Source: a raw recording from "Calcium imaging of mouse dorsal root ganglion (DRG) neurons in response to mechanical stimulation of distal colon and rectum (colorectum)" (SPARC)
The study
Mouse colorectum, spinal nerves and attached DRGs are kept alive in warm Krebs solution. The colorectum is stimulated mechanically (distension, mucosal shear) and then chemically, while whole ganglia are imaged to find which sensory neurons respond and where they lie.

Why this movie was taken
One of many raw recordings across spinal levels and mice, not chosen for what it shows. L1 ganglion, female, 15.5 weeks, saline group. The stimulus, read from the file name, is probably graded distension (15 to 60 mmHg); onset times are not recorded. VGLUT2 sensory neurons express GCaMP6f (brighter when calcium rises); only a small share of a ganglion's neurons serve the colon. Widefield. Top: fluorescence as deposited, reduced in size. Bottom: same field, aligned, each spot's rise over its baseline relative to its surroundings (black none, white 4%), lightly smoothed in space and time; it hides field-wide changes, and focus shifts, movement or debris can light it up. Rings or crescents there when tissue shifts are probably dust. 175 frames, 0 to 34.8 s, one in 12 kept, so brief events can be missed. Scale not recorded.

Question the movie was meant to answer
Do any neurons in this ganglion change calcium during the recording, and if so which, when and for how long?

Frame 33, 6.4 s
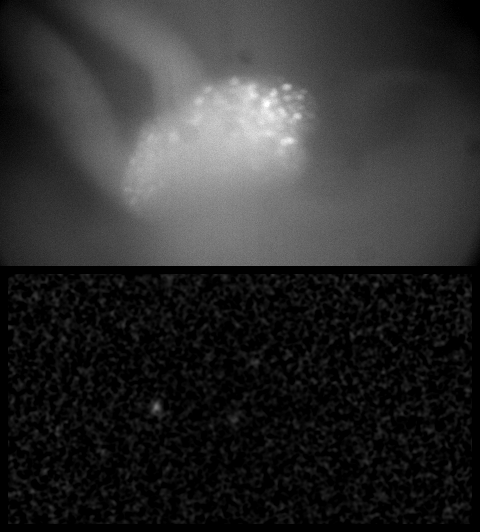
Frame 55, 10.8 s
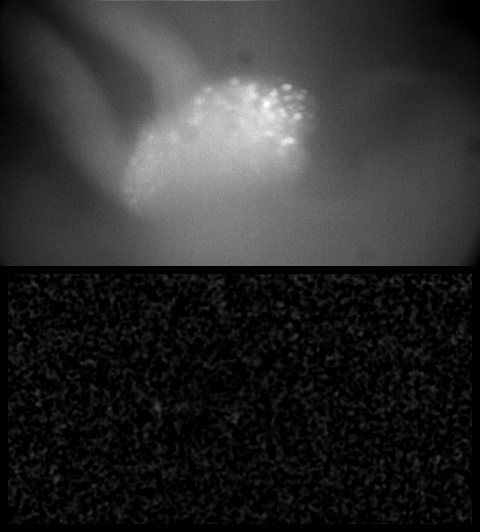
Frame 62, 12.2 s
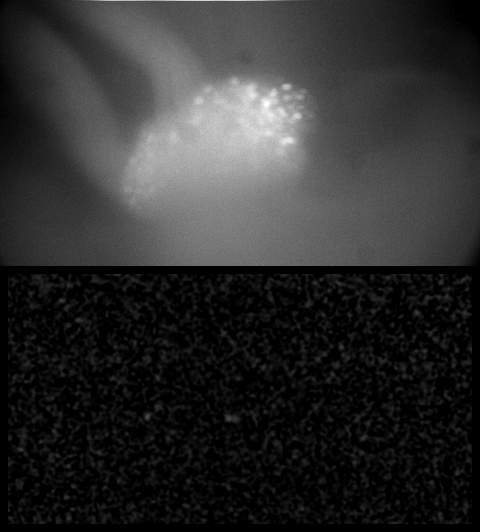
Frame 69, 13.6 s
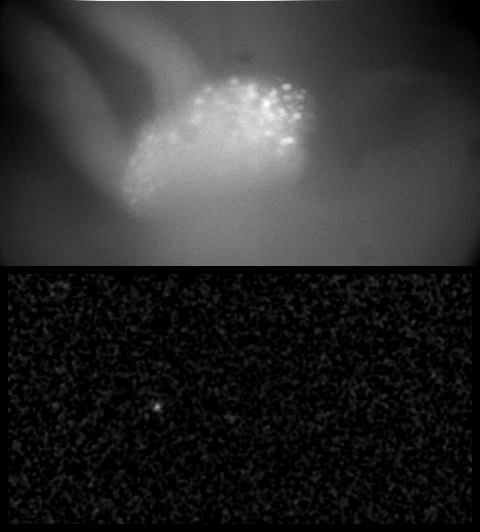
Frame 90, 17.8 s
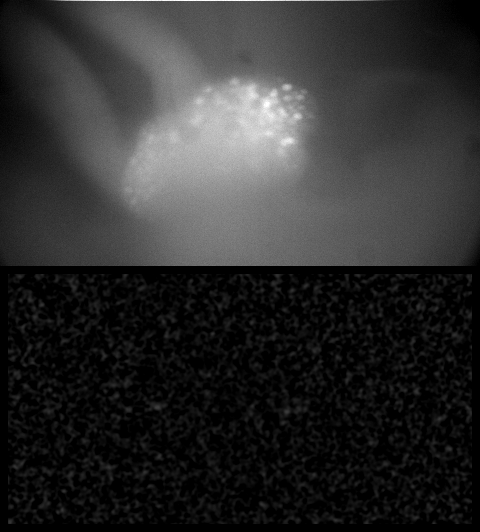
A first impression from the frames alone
A probably distension-sensitive neuron responds to three presumed steps but not to the fourth and largest. Seen: the neighbour's calcium is raised at about 6-11.5, 12.2-18.3 and 18.7-21.8 s. Each bout starts within a few tenths of a second of a ganglion displacement. At the displacement of about 24.9 s, the largest, its site stays dark while the adjacent trunk-most cell is at its strongest. The third bout also ends before that displacement does. Inference: if displacement follows pressure, the output shortens and then fails as the stimulus grows, the reverse of simple graded coding. Adaptation, afterhyperpolarisation, spike failure before the soma, or a change in gut wall tension could each cause this. A focus change or suppression by surround subtraction next to a very bright cell could also hide a response.

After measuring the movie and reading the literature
One gut neuron drops out at strongest stretch
One sensory neuron lit up during three growing movements, presumed stretches of a mouse's lower bowel, but not during the fourth and largest; in a repeat recording it gave at most a brief flicker then, and whether it tired or is switched off by strong stretch is untested.

What is missing comes first: no shuffled steps, no pressure log, no full frame rate and no voltage record. The cause is therefore untested, and strength cannot be separated from order.

The L1 ganglion moves in four plateaus of about 5 s, each larger than the last (0.35 to 0.74 px). This matches the published 15, 30, 45 and 60 mmHg steps; that displacement stands for pressure is inferred.

One neuron, beside the trunk-most cell, rises by means of 1.8, 1.6 and 0.7% in the first three steps and not in the fourth (-0.75%; null about +/-0.5%). Its third bout ends near 21.5 s, about 2 s before the step, while the tissue is still. Unsubtracted and unaligned traces agree. Image texture softens by only 4% in step four, and wider discs catch no blurred response. Keeping one frame in 12 should not hide a sustained response, but could hide a brief one.

In a repeat staircase the same cell gives 0.8, 0.8, 0.6 and -0.1%, with a brief sub-threshold flicker early in step four. There the trunk-most cell is flat, so it cannot explain the failure. Across both staircases the cell rises in 6 of 6 earlier steps and has no mean rise in 2 of 2 fourth steps. It is quiet before the first movement and starts 0.6-1.2 s after it in 4 of 4 recordings, including two of luminal flow. It is therefore very probably a mechanosensitive afferent; that it serves the colon is inferred.

Why does it lapse? Run-down is likeliest, about 50%. The first bout has the highest peak in 3 of 4 recordings, and one bout fades at constant load. Colonic splanchnic afferents are known to adapt and to shrink on repeats (PMC4220011). Three measurements speak against it: in the repeat staircase the first bout has the smallest peak and nothing declines before step four; a late flow response at 25-28 s is still 2.0%; and a T13 cell in another mouse rises before falling (6.8, 10.9, 9.5, 2.7%). Silence caused by strong pressure stays possible, about 13-15%, but the T13 cell is not silent, and our cell also skips two small flow cycles. Changed wall tension is equally untested.

The source group defines low-threshold and muscular-mucosal afferents as answering all four pressures, so this cell fits poorly. I found no text on drop-out, but figures were not viewable. What remains new is one soma lapsing at the top step, twice. "Reverse of graded coding" overstates it.

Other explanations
1. Silence caused by high pressure itself (band-pass or inverted coding), about 15%. For: fourth step fails in 2 of 2 staircases; sharp drop in lyr1_2 after no decline; T13 cell falls at its inferred fourth step. Against: bout 3 of the main movie fades at constant load; brief flicker at step 4 in lyr1_2; the T13 cell is still well above its noise (2.7%, SD 0.5); in shear movie lyr2_3 the cell also gives no bout at the movement cycles near 16 and 23 s, though these are small, so lapses are not confined to strong stimuli.
2. Mechanical change at the ending (slack, contraction, unloading), about 20%. For: timing within steps is irregular in lyr1_2, including a late start in step 3 (19.4 s for a step at 18.0). No wall measurement; untested.
3. Spike failure, depolarisation block or hyperpolarisation at the ganglion as a separate cause, about 5%; untested. The -0.75% in step 4 is just below the null (-0.58) but -0.30% persists at 31-35 s; bleaching or annulus drift may account for it, so no inhibition is claimed.
4. Artefact (focus, alignment, subtraction beside the bright cell), about 4%. Against: raw and unaligned traces agree; discs of radius 5 and 7 px show no rise; no afterglow when tissue returns at 30 s; in lyr1_2 the trunk-most cell is flat, yet the fourth response is still all but absent. A residual: texture does soften 4% in step 4.
5. Irregular intrinsic bursting that happens to miss the fourth step, about 6%. Against: quiet at rest and first onset tied to movement in 4 of 4. For: skipped shear cycles; only two staircases.

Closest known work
Nearest: PMC4220011 (opened, passages): mouse colonic splanchnic nerve; firing adapts within a 60 s distension and peaks shrink on repeats at equal pressure, more without NaV1.9. Same: run-down. Differs: whole nerve, 80 mmHg each time, 9-10 min apart. Left as new: one soma in which calcium lapses at the top of a rising staircase, twice.
PMC6513768 (opened): same GCaMP6f preparation, lumbosacral; same classes, defined as answering all four pressures. No drop-out class in what I read.
PMC13254814 (opened, passages, preprint): bladder type II units plateau during slow filling but rise with noxious filling; rare constitutively firing units are inhibited by noxious stimuli. This cell is silent at rest, so differs from the latter.
PMC6288476 (opened, passages, review): splanchnic muscular afferents adapt faster than pelvic; muscular/mucosal afferents said to be pelvic only, whereas PMC7991386 lists that class for both pathways. I do not assign this cell to it, since shear also moved the tissue.
PMC4686302 (opened, passages, model): T-junction conduction failure; candidate mechanism only.
PMC3791392 and PMC8967724 (opened, passages): no matching result seen.

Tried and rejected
Surround subtraction: raw traces agree. Focus: 4% texture loss; wider discs give -0.25 and -0.21% in step 4. Suppression by the bright neighbour: that cell is flat in lyr1_2. lyr1_2 and lyr2_2 as one trial on two cameras: step times differ by about 0.5 s and other cells' activity differs; trace correlation over lags is broad, maximum 0.57, without a sharp lock; I treat them as separate trials, an inference. T13 spots that looked active only in step 4 are bright/dark dipoles, i.e. movement. 20200609 L1: no clear step-locked spot. Excerpting: 1 in 12 frames is kept (5 per second); evoked transients here last about 1.3 s, so it is unlikely to hide a sustained response, but brief or weak events could be lost. The raw panel is reduced in size and 8-bit, so responses under about 0.5% are not excluded. No projection or averaging of trials was used.

